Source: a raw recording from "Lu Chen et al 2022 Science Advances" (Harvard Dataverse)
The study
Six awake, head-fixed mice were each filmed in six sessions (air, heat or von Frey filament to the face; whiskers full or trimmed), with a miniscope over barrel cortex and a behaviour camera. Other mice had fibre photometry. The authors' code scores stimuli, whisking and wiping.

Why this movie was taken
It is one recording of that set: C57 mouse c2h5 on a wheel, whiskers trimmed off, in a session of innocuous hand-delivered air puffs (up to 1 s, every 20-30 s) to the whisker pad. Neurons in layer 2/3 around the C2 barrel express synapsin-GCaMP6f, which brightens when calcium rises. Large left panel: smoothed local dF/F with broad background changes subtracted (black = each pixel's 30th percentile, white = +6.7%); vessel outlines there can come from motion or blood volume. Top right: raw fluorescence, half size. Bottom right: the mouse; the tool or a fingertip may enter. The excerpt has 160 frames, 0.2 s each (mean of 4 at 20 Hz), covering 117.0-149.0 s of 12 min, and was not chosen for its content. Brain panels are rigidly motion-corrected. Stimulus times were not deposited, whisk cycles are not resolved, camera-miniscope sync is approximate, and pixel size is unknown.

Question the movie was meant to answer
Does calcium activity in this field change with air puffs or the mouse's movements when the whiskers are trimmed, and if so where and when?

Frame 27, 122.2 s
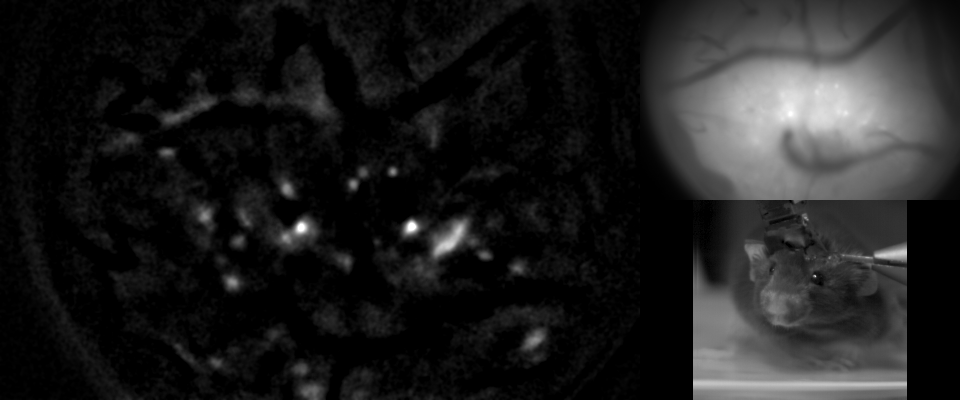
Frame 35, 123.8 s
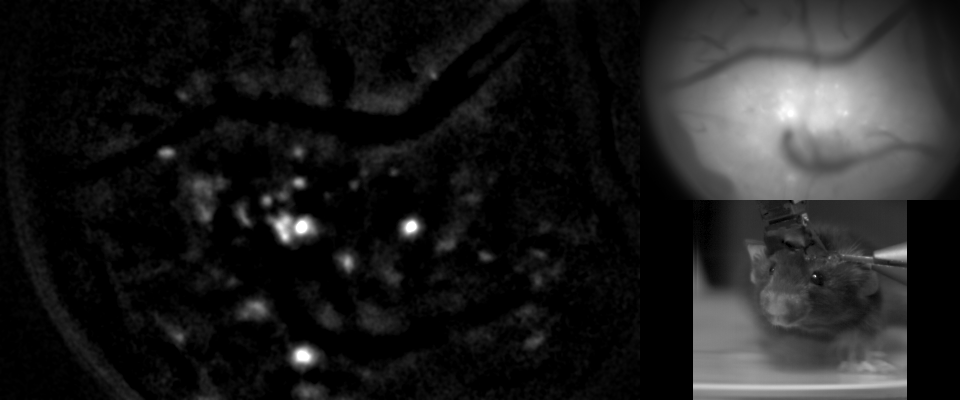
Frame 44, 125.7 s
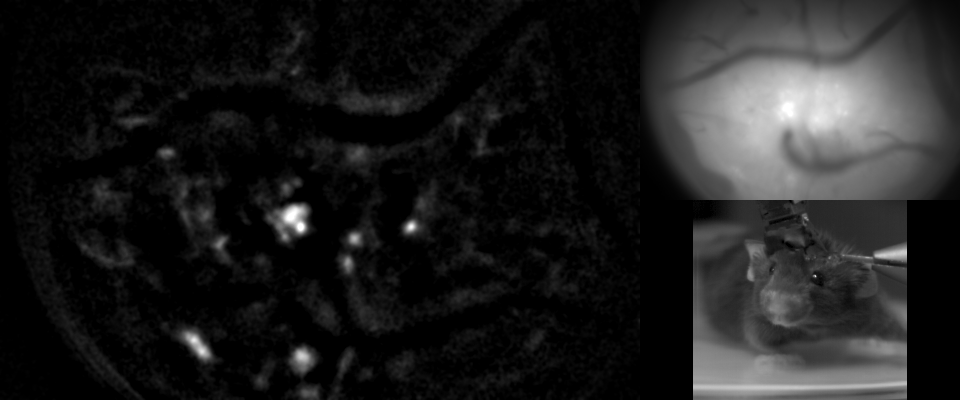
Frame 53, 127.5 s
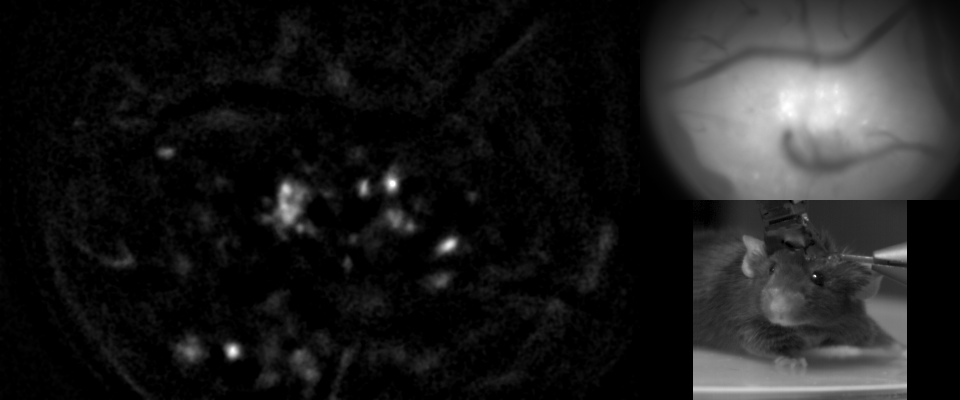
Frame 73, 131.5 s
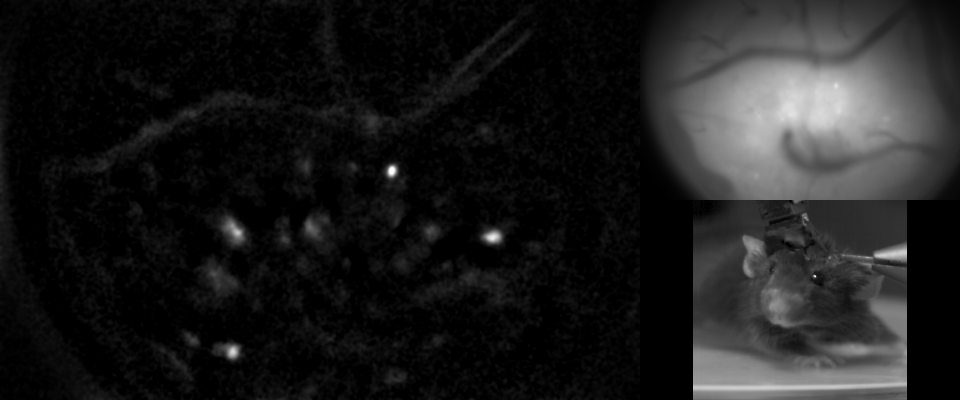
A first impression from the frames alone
One margin soma saturates after both facial reactions at a similar delay. Relative to the vessels, the source that is saturated at 123.2-124.2 s and the one saturated at 143.2-144.4 s lie in the same place. The notes treat them as unrelated. Each becomes strong about 1.5-2 s after the field-wide peak, stays bright for seconds and then fades. It is not prominent in the sampled frames between about 128 and 141 s, even though the mouse moves by itself at 131.5-135.7 s. It could be one late, reaction-linked cell within the apparent turnover, driven by persistent recurrent activity, arousal or delayed facial input. That it is the same cell is inferred from position by eye, and two events could coincide by chance.

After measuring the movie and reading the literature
One barrel-cortex cell fires after both face puffs
In a mouse with trimmed whiskers, one cell-sized spot in the whisker area of cortex lit up for seconds after each of two presumed air puffs and not during three movements without the hand, but it started a second later after one puff than the other, and two events cannot show what drives it.

What speaks against the claim comes first. The "similar delay" is wrong: the source starts 1.7 s after eye closure in one event and 0.7 s in the other, and a constant camera offset cannot explain that. The tests that would settle a link to the facial reaction, many puffs over the full 12 minutes and the untrimmed session of this mouse, cannot be run here. Simple counts do not exceed chance: two of 78 sources were strong after both puffs and weak elsewhere, against 0.53 in shuffled traces (p=0.10), and 26% of control window pairs contain such a source.

What is seen is that the two bright spots are the same source. Their centres lie under 1 px apart in a spot 16-17 px wide, with patch correlation 0.97, and it is as compact as other bright sources. It was active in 2 of 2 bouts that included the hand and had no large event in 3 of 3 without it, only one of which was long. The weak signal at 132 s is centred 8-13 px lower and is brighter there than at the core. A regressor for the two puffs ranks this source first of 78 (r=0.86); after correcting for picking the best source p=0.022, but the delay and decay were chosen from this source. Plain movement also ranks it second (r=0.60), so movement and puff are not separated.

Processing is not the cause of the events: raw fluorescence rises 12% and 11% without clipping. The 0.2 s averaging cannot create events of 3 s, although the clipped display exaggerates "saturation". Background subtraction and a vessel-bounded glow beside the source at frames 126-128 may shift the second onset. The 32 s excerpt could well have produced apparent selectivity, because it holds only two puffs.

Among five other movies, c2h4 has one similar source with two slow events, visible in raw (13.3 and 12.0 against 1.4 between); it sits beside a vessel and changes shape early on, so it is weaker evidence. That mouse barely moved afterwards. Two trimmed movies give uncertain candidates; two whisker-intact movies give none, one with unclear stimulus times.

The best reading is one neuron recruited by the reaction to the puff, by arousal, movement or reafference. The cause is untested. Seconds-long layer 2/3 activity at run onset is known (PMC6565743, opened); thalamically driven persistence is shorter (PMC6370338). What remains as new is one source with this selectivity in a whisker-trimmed mouse. The source paper could not be read.

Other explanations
(1) Chance: a spontaneously active cell picked after the fact from 78 sources, about 30%. For: the counts above and the unequal onsets. Against: p=0.022 best-source test, c2h4.
(2) Movement or posture after the puff rather than the puff, about 40% and counted inside the best explanation. For: the target ranks 2 of 78 with a plain camera-motion regressor, r=0.60; back-motion peaks near 123.0 and 142.8 s lie close to the half-rises; running follows both puffs. Against: 0 of 3 hand-free bouts, one of them with similar mean motion (5.8 vs 6.0 and 5.0); the c2h4 mouse is almost still afterwards (1.5-1.8 vs 0.8).
(3) Fixed-latency late sensory drive such as POm persistence, about 5%: the 1 s onset difference argues against it, as does a published duration of about 0.76 s.
(4) Motion, vessel or neuropil artefact, about 5%: a vessel-bounded patch brightens beside the source in frames 126-128, and could make the second onset look earlier; the compact core is present in raw.
(5) Two neighbouring cells, about 5%: centres under 1 px apart, but cells stacked in depth cannot be separated in one-photon data.

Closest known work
PMC6565743 (opened, passages), nearest: in head-fixed mice 32% of L2/3 barrel-cortex neurons increase at run onset without touch, for several seconds; touch gives sustained L2/3 activity. Left as new: one source, in a whisker-trimmed mouse, large after 2 of 2 puffs and not in 3 hand-free bouts.
PMC6370338 (opened, passages): POm stimulation in rat gives persistent L2/3 depolarisation from about 0.16 s, lasting about 0.76 s; optogenetic, membrane potential, far shorter.
PMC9243138 (opened, passages): longer-latency tactile neurons in dysgranular than barrel-field L2/3; no seconds-long delayed response in the passages read.
PMC8660016 (abstract only): POm follows whisking even after facial paralysis; thalamus.
PMC9250522 (abstract only): odours alter barrel-cortex cells partly without whisking; odour stimulus.

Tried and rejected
Distinct footprints (rejected). Raw clipping (rejected). Fixed delay (rejected). 132 s event as a full event of this cell (mostly rejected). Whole-field repeat: pattern correlation 0.34, below the control 95th percentile 0.46. c2h4 candidate: patch correlation between its events is 0.88, its shape changes early in event 1 (centre y80 to y66) and it lies beside a vessel, so it is less clean than the target; the raw timing script in a check failed and was replaced by checks. Moving the two-event template by a few frames also fits: at start frame 24 best r is 0.87, at 28 0.80, at 32 0.79, and far from the puffs 0.45-0.73. Single-trace shift p of 0.000 is not used as evidence because the trace is smooth and short. Not runnable: full-session alignment, same cell in the untrimmed session, CNMF-E.

